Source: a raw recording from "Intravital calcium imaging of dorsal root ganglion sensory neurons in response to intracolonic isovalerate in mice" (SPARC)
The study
The authors image intact L6 dorsal root ganglia, exposed by laminectomy, in isoflurane-anaesthetised NaV1.8-GCaMP6s mice aged 10-30 weeks, with the spine held in a stereotactic frame. Isovalerate (200 μM) is given through a rectal catheter; a separate group first receives alosetron, a 5-HT3 receptor antagonist, 10 minutes earlier.

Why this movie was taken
It is one of many recordings from females (16) and males (22), made to compare neuronal activity at baseline and after isovalerate, with and without alosetron. This mouse is in the isovalerate enema group without alosetron. It was not chosen for what it shows and may be uneventful. Single-panel confocal movie; grey is GCaMP6s in NaV1.8 neurons (brighter when calcium rises). 431 frames over about 437 s, roughly 1 per second; 1.66 µm per pixel, field about 850 µm wide. Lightly smoothed, gamma 0.7, one contrast throughout. Movement is not corrected, so shifts or focus changes can alter brightness. Enema time and the protocol step covered are not recorded; no labels identify individual structures.

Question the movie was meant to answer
Does the calcium signal of sensory neurons in the ganglion change during the recording, and if so, in which cells and when?

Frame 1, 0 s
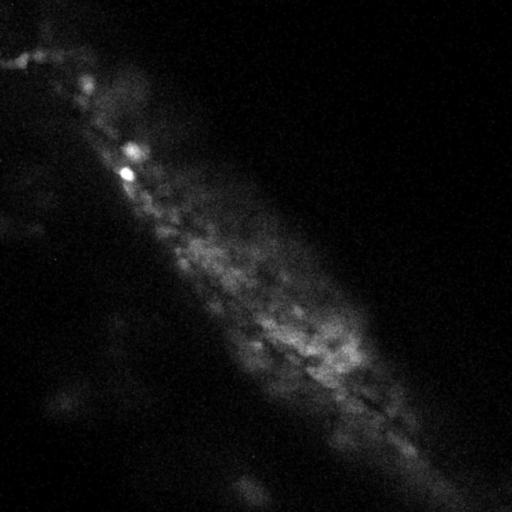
The L6 dorsal root ganglion holds the cell bodies of sensory neurons whose peripheral axons run to tissues including the colon and whose central axons enter the spinal cord. NaV1.8 restricts GCaMP6s mainly to nociceptors and other small-to-medium afferents. When such a neuron fires, its spike can invade the soma and open voltage-gated calcium channels, so GCaMP6s brightens within about a second and fades over seconds. Isovalerate, a microbial branched-chain fatty acid, is known from other work to excite enterochromaffin cells, whose serotonin can drive afferent endings through 5-HT3 receptors; with no alosetron here, that route is open. Only a minority of L6 neurons innervate colon, so any response should be sparse.

At the start, most of the ganglion looks quiet: an elongated, tapering body of dim, crowded somata and probably axon bundles, many blurred by depth. Two or three compact profiles near its upper narrow end, about 25 µm across and so soma-sized, stand out well above their neighbours. They may be firing spontaneously, holding high resting calcium, or simply expressing more indicator; one frame cannot separate these. The brighter patch in the lower ganglion is diffuse, and may reflect dense labelling or better focus rather than activity.

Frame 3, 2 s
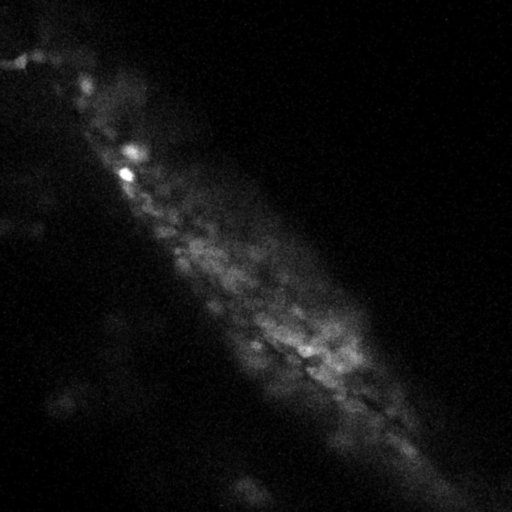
A few neurons of the lower ganglion are already active, while most of the ganglion stays at rest. Two soma-sized profiles, one at the outer margin of the densely labelled patch and one toward its upper end, are brightest at 0 s and lose roughly half their extra GCaMP6s signal by 2 s. Both probably spiked just before the recording began, and pumps and buffers are now clearing their calcium.

A third profile, about 20 µm across, at the edge of the patch beside the dark cleft, jumps in brightness at 2 s. A spike or short burst opening calcium channels in that one soma fits best: the tissue slides about a micrometre over these frames, but the rise stays confined to one cell when that slide is allowed for. A small focus change cannot be fully excluded from one frame, and a true transient should outlast it and fade over several seconds. Spontaneous firing is known in some sensory neurons (PMC11017743), and nothing here can be tied to isovalerate.

The bright narrow-end somata hold nearly the same signal. Two seconds is too short to tell repetitive firing from steadily high calcium or strong indicator expression.

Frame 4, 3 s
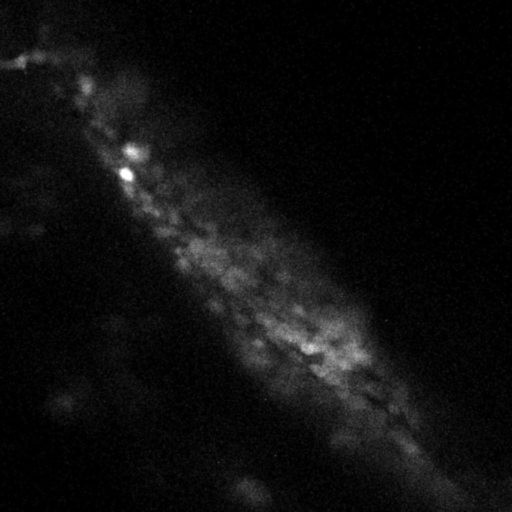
A second neuron in the lower ganglion begins to raise its calcium while the first stays active. The soma beside the cleft keeps most of its raised GCaMP6s signal for another second, no brighter than before, which fits slow clearance of calcium and slow release by the indicator after a spike or short burst. About 120 µm toward the narrow end, a dimmer soma-sized profile that was at baseline at 1 s has climbed over 2–3 s. The soma at the outer margin of the labelled patch is still somewhat raised.

Movement does occur here: the lower ganglion slides about 3 µm at 3 s while the narrow end barely moves, so the tissue is flexing, probably with breathing, rather than shifting as a block. Edges along the cleft change with it. The two active profiles stay compact and soma-sized once this slide is allowed for, so firing is the likelier reading, although a small change in focal depth could still alter their brightness. Activity remains confined to a few cells, and the bright narrow-end somata are unchanged.

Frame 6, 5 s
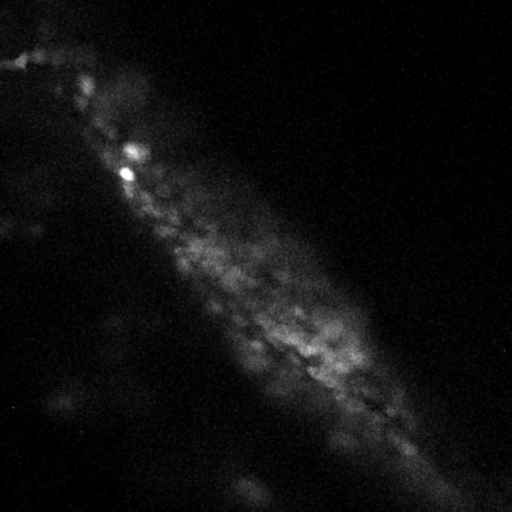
The two active neurons in the lower ganglion reach the later part of their calcium transients. The soma beside the cleft holds its raised GCaMP6s signal through 4 s and has only begun to fade by 5 s. The dimmer soma farther toward the narrow end peaks at about 4 s and is still raised at 5 s. Rises within one or two seconds followed by slower decay suit short spike bursts, with calcium pumped out and buffered as the indicator slowly releases it. The soma at the outer margin of the patch has returned close to rest.

The tissue returns from its brief slide after 3 s, and the cleft edge sharpens again. That flexing explains the crisp edge, but not two cells 120 µm apart following separate smooth time courses while the tissue around each stays steady. Firing is therefore likelier than motion, though the fade is not yet complete.

The bright narrow-end somata hold steady, and no wider group of neurons switches on.

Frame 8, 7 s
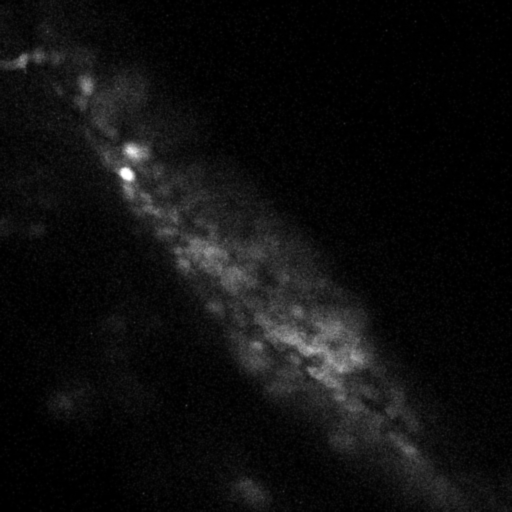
The lower-ganglion neurons finish recovering, and no neuron shows a new calcium rise. The soma beside the cleft falls back near its starting signal at 6–7 s, and the dimmer soma 120 µm away loses more than half of its peak rise over the same two seconds. A rise within a second or two and a fade over about four seconds is what a short spike burst would leave, once pumps and buffers clear the calcium. This completes the test for the cleft cell and makes real firing the better reading.

Other small changes along the cleft look mechanical. The lower ganglion slides briefly again at 6 s and returns by 7 s, while the narrow end stays put, so profiles bordering the cleft soften and sharpen as the tissue flexes, probably with breathing.

The brightest narrow-end somata keep nearly the same GCaMP6s signal for a seventh second. A single transient would have faded noticeably by now, so strong indicator expression, persistently high calcium or sustained firing are better explanations. The very brightest is at the display limit, so a further rise in it could be hidden.

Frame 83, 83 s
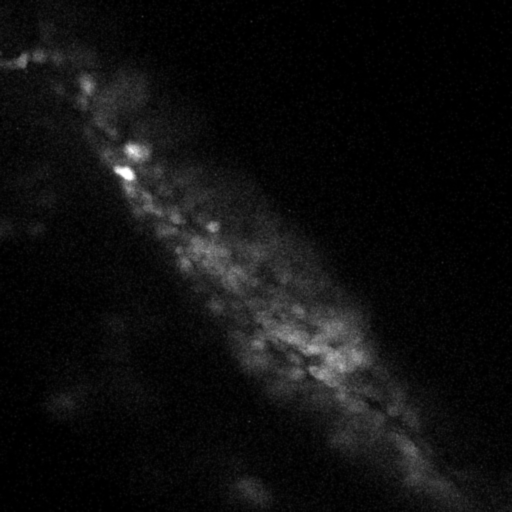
After more than a minute of scattered firing, neurons throughout the ganglion switch on almost together. Between about 75 and 79 s, some 18 cells brighten in sites spread over about 700 µm, from the narrow end to the lower taper. An upper-middle soma, about 20 µm across, rises from baseline within two seconds to its peak at 77–78 s, then fades but remains raised at 83 s. A small cell abutting the brightest narrow-end soma brightens at 76 s, which explains that soma's new extension. Two or more somata beside the cleft, one of them on its far side, and broad profiles in the taper join in and mostly dim within several seconds. The tissue moves little, and the signals are soma-shaped against steadier surroundings, so motion or focus cannot explain the event.

Cells this far apart rising within four seconds suggest a shared afferent input reaching many axons, such as a mechanical or chemical stimulus, or a body movement. Local spread from neuron to neuron fits the wide, gappy pattern less well. The enema time is unknown, so neither isovalerate nor the act of infusion can be named as the trigger.

Before this, single cells fired at different times, including a smaller transient in the same upper-middle soma at about 41 s.

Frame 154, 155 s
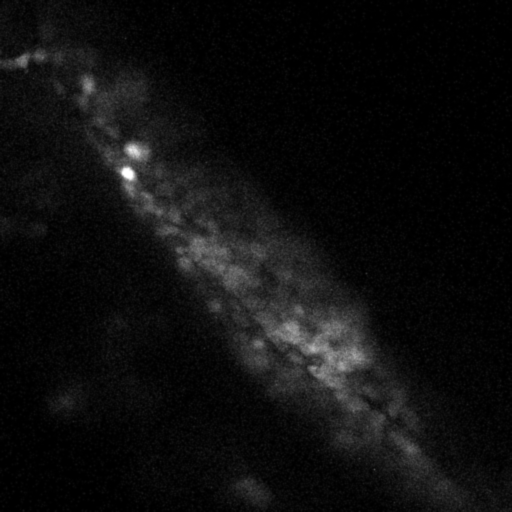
The ganglion-wide activation enters a second wave, then subsides. From about 83 to 90 s, about 16 cells brighten, some for the second time within 15 s. The strongest is a new soma on the narrow-end side of the middle ganglion, about 17 by 26 µm, which climbs from 83 s, stays high at 86–90 s and is nearly recovered by 100 s. A soma on the far side of the cleft peaks again at 87–88 s, and the small cell abutting the brightest narrow-end soma stays raised until nearly 100 s before vanishing. Plateaus of several seconds imply sustained or repeated spiking, not single spikes. A second stimulus, or one input lasting over ten seconds, could produce the two waves; the movie does not report which.

Afterwards firing is sparse again. The upper-middle soma fires once more, rising at 133 s and recovering by about 145 s. Two neighbouring somata in the middle ganglion and one in the labelled patch fire at 136–138 s, so small groups can still be active together. At 153 s a soma about 18 by 26 µm within the patch rises and stays raised at 155 s while its neighbours hold steady, as expected of a short burst. No trigger, including isovalerate, can be assigned.

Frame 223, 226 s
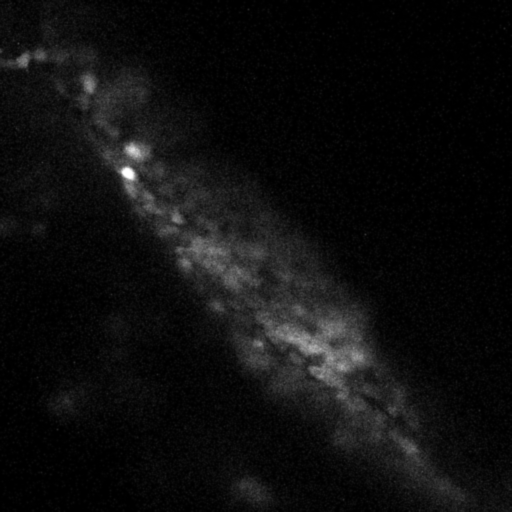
A small sensory neuron on the narrow-end side of the middle ganglion fires again, its second transient. The soma, roughly 17 by 26 µm, blends with its neighbours at 218 s, brightens by 219–220 s, peaks around 221 s and fades to slightly above its starting level by 226 s. It is the cell that dominated the second wave at 83–90 s, and it lies about 55 µm from the upper-middle soma that fired at 76 s, so the two are separate neurons. This rise is about half as large and much shorter than the first, which suggests fewer spikes. Adjacent tissue keeps its signal, so focus is an unlikely cause. A fainter soma toward the narrow end brightens at 222 s and recovers within a few seconds.

Elsewhere, firing over this interval is sporadic and spread over the ganglion. The patch soma raised at 155 s faded smoothly by about 158 s, completing a genuine transient. The cell beside the cleft fired at about 166 s and in a longer bout at 182–195 s. The upper-middle soma and the soma across the cleft both fired at 213–216 s, among about seven cells, a number that chance overlap could give. The bright narrow-end somata show no clear transient. Nothing can be linked to isovalerate.

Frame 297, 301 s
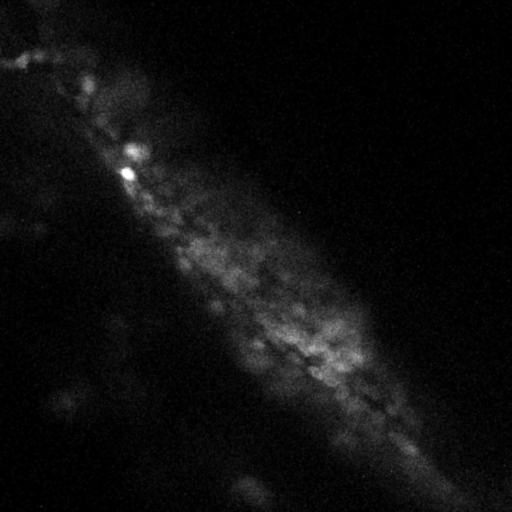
Sensory neurons continue to fire singly and in small groups. The fullest moment is at about 237–246 s, when around a dozen cells fire within ten seconds. The upper-middle soma brightens at 237 s and again at 242 s, the small cell abutting the brightest narrow-end soma fires at 242 s, and a soma at the outer margin of the lower patch also rises. Most of these sites took part in the event at 75–90 s, but many of the ganglion's cells fire repeatedly, so chance overlap remains possible. The response is far smaller than that event, and its cause is not reported.

The cell beside the cleft in the lower ganglion fires three times between 282 and 300 s. Its last transient jumps at 297 s and fades by 301 s, while an adjoining soma stays flat, so spiking explains it better than flexing. Other patch cells fire one at a time at about 255–270 s.

The small neuron that fired at 220 s has recovered and is silent here. The brightest narrow-end somata show no clear transient. The very brightest is at the display limit, but its neighbour, which is not, declines slowly by a few percent, favouring strong expression or high resting calcium over bursting. No sustained population-wide response develops.

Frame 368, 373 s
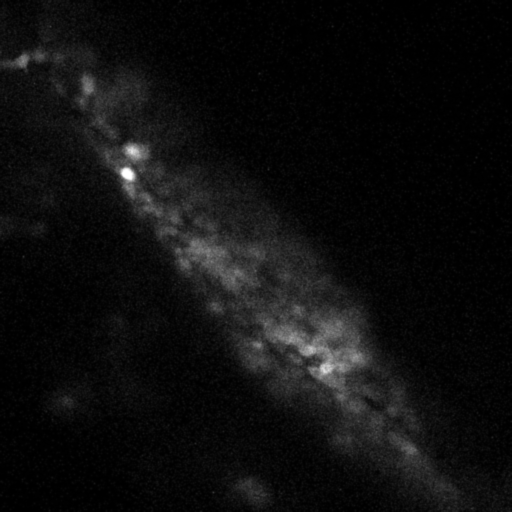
Neurons beside the cleft in the lower ganglion fire strongly, one after another. The largest transient is in a soma about 26 µm across within the labelled patch, which jumps at 350 s, peaks at 351–352 s and dims over several seconds. About eight other sites rise within a few seconds of it, including the upper-middle soma and the small cell abutting the brightest narrow-end soma. Most had joined the event at 75–90 s, so a weaker shared input may be recruiting the same cells, although chance overlap is possible.

A second bout follows beside the cleft. One soma brightens at about 363 s and keeps flickering between high and lower levels until about 371 s, as expected of repeated bursts. About 45 µm farther along, another is inconspicuous until 368 s, brightens at 369 s, peaks at 370 s and dims through 373 s without fully recovering. Its slightly dimmer centre on either side of the peak probably marks a nucleus that largely excludes GCaMP6s, supporting a soma about 20 µm across. Satellite-glia gap junctions increase after colonic inflammation (PMC4602093), but one overlap cannot show coupling here.

The bright narrow-end somata show no clear transient. Isovalerate or spontaneous firing could be responsible.

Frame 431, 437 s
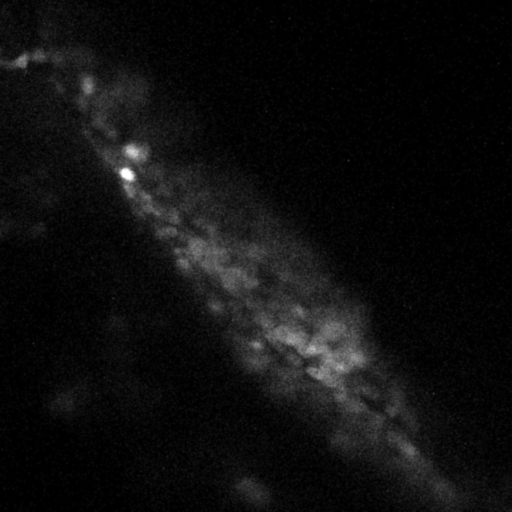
Scattered neurons keep firing to the end, and the ganglion does not settle into silence. Of the two neurons that fired beside the cleft, the one that peaked at 370 s is back near rest within several seconds after 373 s and shows only a small rise near 425 s. The other fires again at 377 s and then in a long, flickering bout from about 411 to 427 s, as repeated bursts would produce before pumps and buffers could clear each calcium load. It is near rest by 430–437 s.

Other cells overlap with this bout. A soma at the outer margin of the labelled patch fires from about 411 s and one at its upper edge from 416 s. A soma toward the middle ganglion brightens in steps from 424 s, and one at the upper margin of the lower patch peaks at about 428 s. Both are fading at 430–433 s, which explains the fuller profiles there better than tissue flexing does. The upper-middle soma also fires weakly near 424 s.

The brightest narrow-end somata show no clear transient, still favouring strong expression or persistently high calcium. No ganglion-wide activation is present in this interval. Without the enema time, these events could be spontaneous or isovalerate-driven.

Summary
The L6 ganglion houses NaV1.8 sensory neurons whose spikes can open calcium channels in the soma, brightening GCaMP6s until pumps and buffers clear the calcium. Throughout the movie, individual neurons fire brief transients at scattered times, about 20–30 a minute across some 55 active sites. Against this background stands one coordinated event: some 18 cells rise at 75–79 s, and about 16, partly the same cells, at 83–90 s. Together they cover about 27 sites spread over 700 µm. Most recover by 100 s. So many starting together exceeds chance overlap of independently firing cells, and the tissue moves little, so movement does not explain it.

Smaller groups follow near 242 s and 350 s. The cell beside the cleft fires at about 2, 103, 166, 182–195, 282–300, 340, 363–371, 377 and 411–427 s. The brightest narrow-end soma shows no clear transient, but it sits at the display limit.

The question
Yes, the calcium signal changes, in a substantial set of neurons. The main change is the two-wave event at 75–90 s, with the upper-middle soma, the small cell abutting the brightest narrow-end soma, somata beside the cleft and cells in the taper in the first wave, and a middle-ganglion soma strongest in the second. Sporadic firing occurs before and after it, without a lasting rise in activity. Without the enema time, the event cannot be assigned to isovalerate, to the infusion itself or to body movement, and nothing identifies colonic afferents. In earlier work, isovalerate excited only 2.2% of imaged neurons in females, whose basal activity was higher than in males (reviewed in PMC13257258), so ongoing firing here is not surprising.

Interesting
1. The event at 75–90 s recruits widely separated cells almost together. Clustered firing of adjacent neurons is known after nerve injury and was absent in sham mice (PMC12140901), but this wide, gappy pattern looks more like shared afferent input; I am fairly confident of the synchrony and unsure of its cause. Another female given isovalerate without alosetron shows a comparable event, while two alosetron females and one isovalerate male do not, but this is too few mice, at unknown protocol steps, to credit the drug. Aligning enema time, colonic pressure and limb movement across all animals, with vehicle, would test it.

2. A few cells fire almost like clocks: one in the taper about every 43 s and two in the middle ganglion about every 64–68 s, each on its own schedule and more regularly than random firing. Separate schedules argue against breathing or drift. Slow membrane oscillation or rhythmic input from an organ could drive this; blocking the peripheral nerve with lidocaine would separate them.

3. The cell beside the cleft has more bouts after about 280 s (eight, against four before), although the ganglion as a whole does not become more active. Bursting in one cell or growing drive to it could explain this; my confidence in a trend is low. Longer recordings aligned to the enema would test it.

